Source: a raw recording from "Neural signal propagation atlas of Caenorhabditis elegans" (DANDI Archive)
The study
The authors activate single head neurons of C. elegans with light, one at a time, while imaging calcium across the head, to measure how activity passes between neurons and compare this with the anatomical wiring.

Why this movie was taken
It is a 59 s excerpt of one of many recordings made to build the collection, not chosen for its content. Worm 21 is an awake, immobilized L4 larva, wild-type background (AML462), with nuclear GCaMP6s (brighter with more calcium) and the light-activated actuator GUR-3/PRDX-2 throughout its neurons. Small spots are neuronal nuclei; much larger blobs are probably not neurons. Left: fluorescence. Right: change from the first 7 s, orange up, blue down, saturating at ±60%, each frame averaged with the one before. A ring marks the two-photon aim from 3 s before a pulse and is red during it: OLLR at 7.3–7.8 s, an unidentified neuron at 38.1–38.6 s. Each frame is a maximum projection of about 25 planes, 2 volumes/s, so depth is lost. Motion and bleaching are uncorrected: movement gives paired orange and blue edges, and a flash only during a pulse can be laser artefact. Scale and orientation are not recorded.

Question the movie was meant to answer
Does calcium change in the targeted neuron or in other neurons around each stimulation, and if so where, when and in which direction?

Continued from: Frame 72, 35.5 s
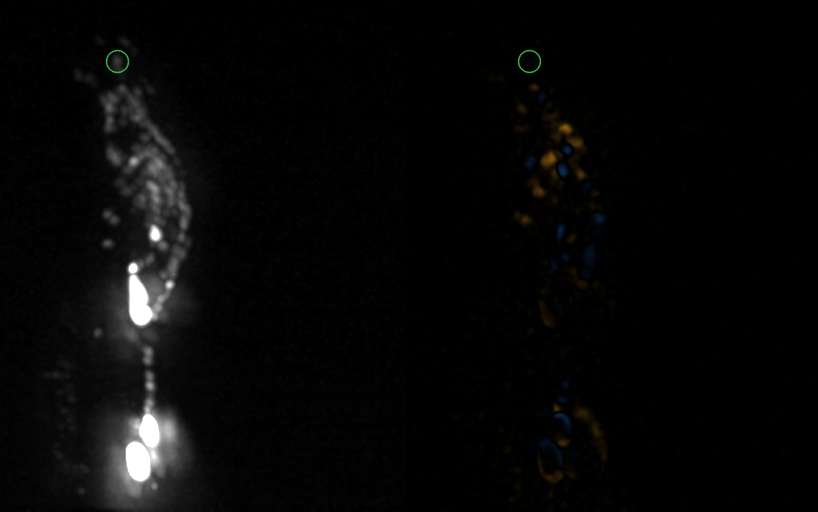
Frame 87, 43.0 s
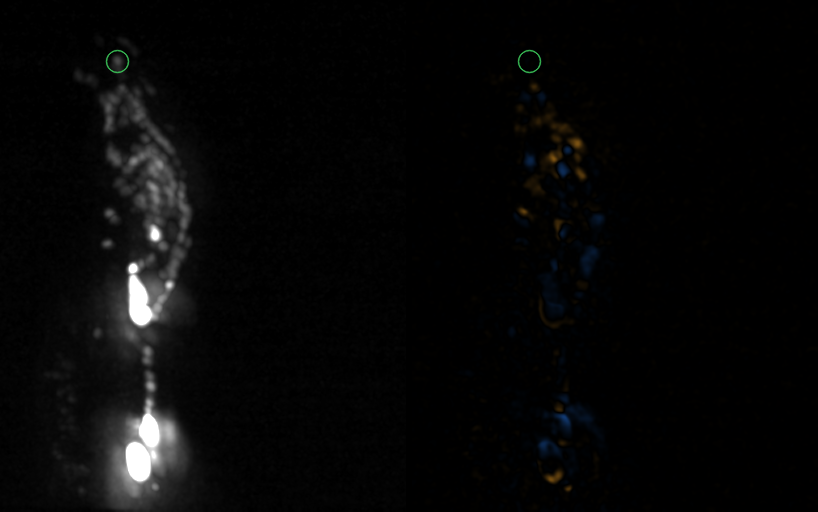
The second targeted neuron shows no detectable calcium response. Its nucleus has no sustained gain or loss from 39.0 to 43.0 s, and it does not even flash during the pulse, although a faint haze across the field at 38.5 s shows that the laser was on. The light may have missed the cell in depth, GUR-3/PRDX-2 may have depolarized it too weakly, or calcium may have risen too little in this dim nucleus to register.

The clearest change around the pulse is in the small nucleus at the edge of the ganglia, which ends its long rise: it falls from about 45% above baseline at 36.5 s to baseline at 38.5–39.0 s and stays there. Its fall starts about a second before the light, so it was probably ending on its own. The first anterior candidate keeps sinking slowly, to about a fifth below baseline, as it did before the pulse. OLLR stays near baseline.

The bright nucleus and anterior large body change at 36.5–37.0 s and recover by 38.0 s, a pre-pulse twitch by its speed. Afterwards the anterior large body is dim with a brighter rear rim, and the posterior halo dims, then partly recovers by 42.0 s. Both resemble earlier posture shifts, though movement triggered by the pulse cannot be excluded from one trial.

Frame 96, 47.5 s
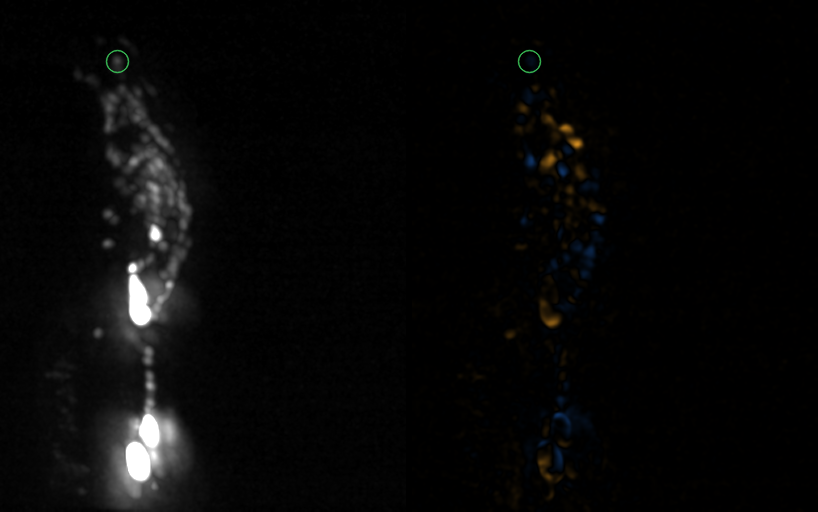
The worm keeps rocking between two postures, and no neuron shows a new response in the seconds after the second pulse. The anterior large body, the isolated nucleus near it and one flank of the hindmost body are dim at 44.5 s, brighter at 45.0 s, dim again at 46.0 s and brighter at 47.0–47.5 s. The posterior halo mostly does the reverse, brightening at 44.5 s and dimming at 47.0 s. Opposite swings this fast suit tissue tilting or moving in depth, probably through weak muscle contraction, rather than calcium cycling in several cells at once.

The second target shows only a faint loss at 47.5 s, within flicker, so no delayed rise appears about nine seconds after its pulse. The forward patch and the nucleus behind it stay bright throughout but strengthen as the bodies brighten, so movement adds to whatever calcium they hold. Their gains predate this pulse. The edge nucleus drifts below its starting level after its long rise, and the first anterior candidate remains low. Part of the curved row behind the ganglia stays dim through both postures without visibly shifting sideways, so lowered calcium or a lasting tilt in depth is more likely than a sideways displacement.

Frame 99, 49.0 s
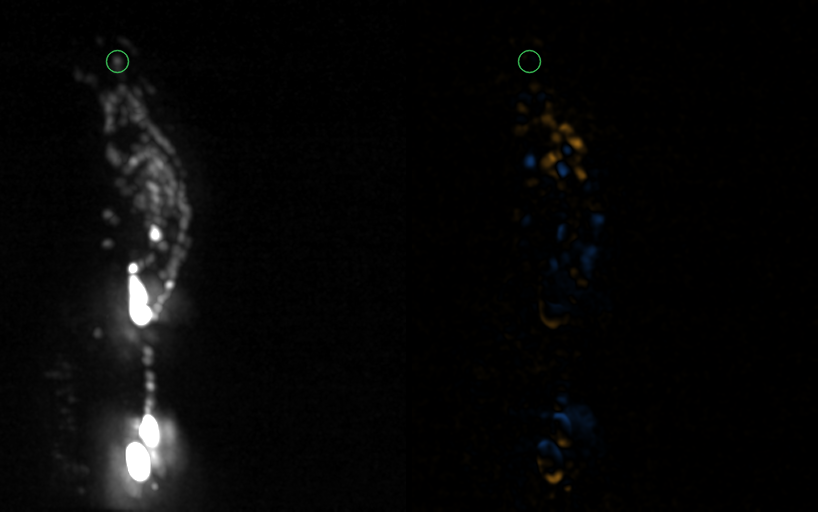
The worm shifts posture again between 48.0 and 48.5 s. The anterior large body loses its broad gain and keeps only a bright rear rim, the isolated nucleus near it returns to baseline, and one flank of the hindmost body turns from gain to loss. Several structures changing together within half a second fits weak muscle contraction better than shared calcium clearance. The posterior halo, almost recovered at 48.0 s, dims again as the bodies dim instead of reversing with them, so my picture of just two alternating postures was too simple.

The forward anterior nucleus keeps most of its gain through this shift, and its dim neighbours stay dim. The second candidate loses nearly half of its gain by 48.0 s and barely recovers by 49.0 s, another swing with posture. The steadier cells keep both their positions and their brightness, so sustained differences in calcium are more plausible than lasting displacement. Weak gains in the middle ganglia fade, while part of the curved row behind stays dim.

The second target's faint loss disappears by 49.0 s, confirming flicker rather than a delayed response.

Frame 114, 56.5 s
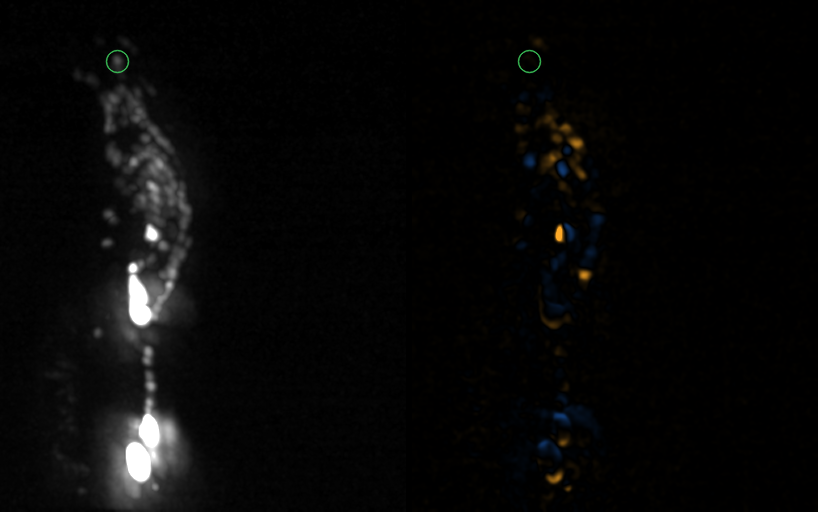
One neuron near the rear of the curved row, beside the anterior large body, switches on. Its nucleus steps up at 51.5 s and climbs to about 55% above baseline by 55.0 s, where it stays through two body twitches. In the fluorescence a distinct round spot appears where the row was uniform, while the nuclei beside it hold their places and do not brighten. Slow calcium accumulation in one spontaneously active neuron is therefore much more likely than a shift along the row. Starting some 13 s after the pulse, it cannot be tied to the second target, which stays near baseline.

The worm makes two more brief local twitches near the bright nucleus behind the ganglia. This nucleus leans slightly one way at 51.5 s, jumps the other way at 52.5 s with a saturated gain on its leading flank, is back at 53.0 s and repeats this at 56.5 s. Like the 20.5 s event, this is probably weak body-wall or pharyngeal contraction, not neuronal firing.

The anterior candidates and their dim neighbours hardly change, consistent with sustained calcium differences.

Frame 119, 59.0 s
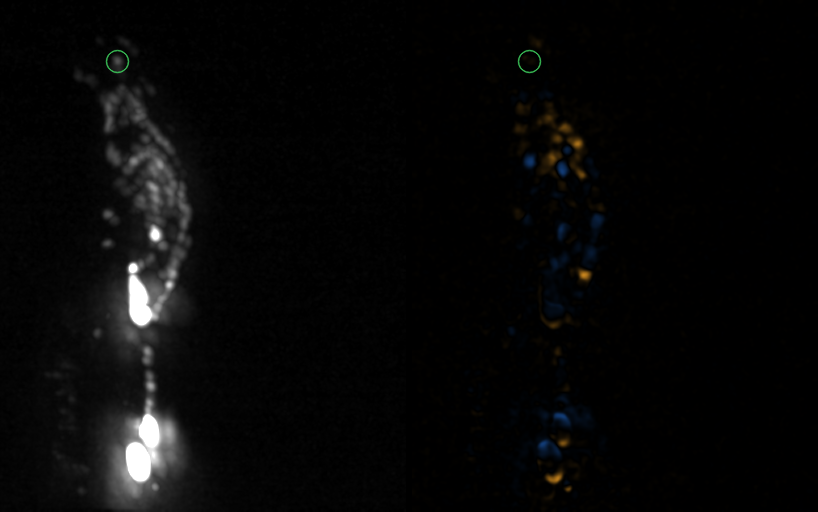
The worm relaxes from its last twitch, and the excerpt ends without a new neuronal response. The bright nucleus behind the ganglia is back in place by 57.0 s, and its saturated gain, carried over by averaging, is gone at 57.5 s, leaving the old dim flank. GCaMP6s would not clear that fast, so displacement again explains it. The isolated nucleus and anterior large body dim slightly together at 59.0 s, like earlier depth shifts.

The rear nucleus of the curved row keeps its gain, about 40–60% above baseline, and the anterior candidates and their dim neighbours keep theirs. These nuclei hold their positions, so sustained calcium differences are the better reading.

The round body shows no second transient about 47 s after the first began. With defecation cycles of about 50 s in other work [PMC9374441], the excerpt ends too early for this to count against the gut-rhythm guess.

Overall, OLLR showed a sharp flash that was partly laser light and at most a small rise behind it, the second target nothing detectable. Several other neurons rose or fell, but none in a way convincingly linked to either pulse; single trials cannot exclude weak connections.

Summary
The head neurons of C. elegans mostly signal with graded voltage changes. Depolarization opens calcium channels, and nuclear GCaMP6s reports the calcium with some lag. GUR-3/PRDX-2 lets light depolarize one neuron, so that others can be checked for a response.

The ganglia began near rest. OLLR, pulsed at 7.3–7.8 s, flashed to about 50% above baseline in the 8.0 s volume, was about 15% up at 8.5 s and averaged about 10–15% up until roughly 16–18 s, close to its flicker. The second target, pulsed at 38.1–38.6 s, showed no detectable change.

The clearest slow transient was in a large round body, probably not a neuron: it rose about fourfold from 12.0 s, stayed high to about 17 s and cleared by 23.0–23.5 s. Several neurons changed in place: an anterior nucleus rose 45% by 19.0 s, decayed by 24.0 s and later sank below its start; an edge nucleus was up from 24.5 to 38 s; a rear nucleus of the curved row rose from 51.5 s; and one ganglion nucleus faded from about 6–8 s on.

Much other change was movement, probably from weak muscle contraction, with local twitches at 20.5, 36.5, 52.5 and 56.5 s and repeated posture shifts between them.

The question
The movie answers this partly. OLLR may have risen slightly: the 8.0 s flash overlaps laser haze and the 8.5 s map carries it over, so only the small later excess counts, and a few unstimulated nuclei drifted as much. In another recording of this collection a targeted neuron flashed for one volume and returned to baseline, while a different target stayed up for over ten seconds; OLLR shows the flash clearly and the plateau only weakly. The second target showed neither flash nor sustained change.

No other neuron rose convincingly in time with either pulse. The fading nucleus is the best candidate for a fall after OLLR's pulse, but it dipped slightly beforehand. The edge nucleus fell across the second pulse, but its fall began about a second earlier. The round body and the other rises came four seconds or more after the pulses. One trial cannot link any of them. Weak, slow or movement-masked responses remain possible, and missing responses do not show missing connections.

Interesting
1. The round body had one slow transient of about eleven seconds (12.5 and 22.0 s frames). It could be calcium release in a gut or other non-neuronal cell. I am fairly confident that calcium rose, but not of the cell type or any link to OLLR. The excerpt ends before a second 50 s gut cycle would be due. Cell-specific markers, longer recordings and repeated or sham pulses would test both.

2. Three neurons made large rises at separate times (19.5, 26.5 and 56.5 s frames), each in place and unmatched by its neighbours. They are probably spontaneous activity. Confidence is fairly high that calcium changed, as their positions held, but depth tilt is not fully excluded. Three-dimensional tracking against a calcium-insensitive nuclear marker, with cell identification, would decide.

3. One ganglion nucleus dimmed by about 15% within five seconds of OLLR's pulse and about 30% by the end, while most nuclei kept their brightness (12.5 and 59.0 s frames). It could be inhibition downstream of OLLR or a spontaneous fall. Confidence in the fall is moderate and in the link low, because it seemed to start before the light. Repeated OLLR and sham pulses would test it.

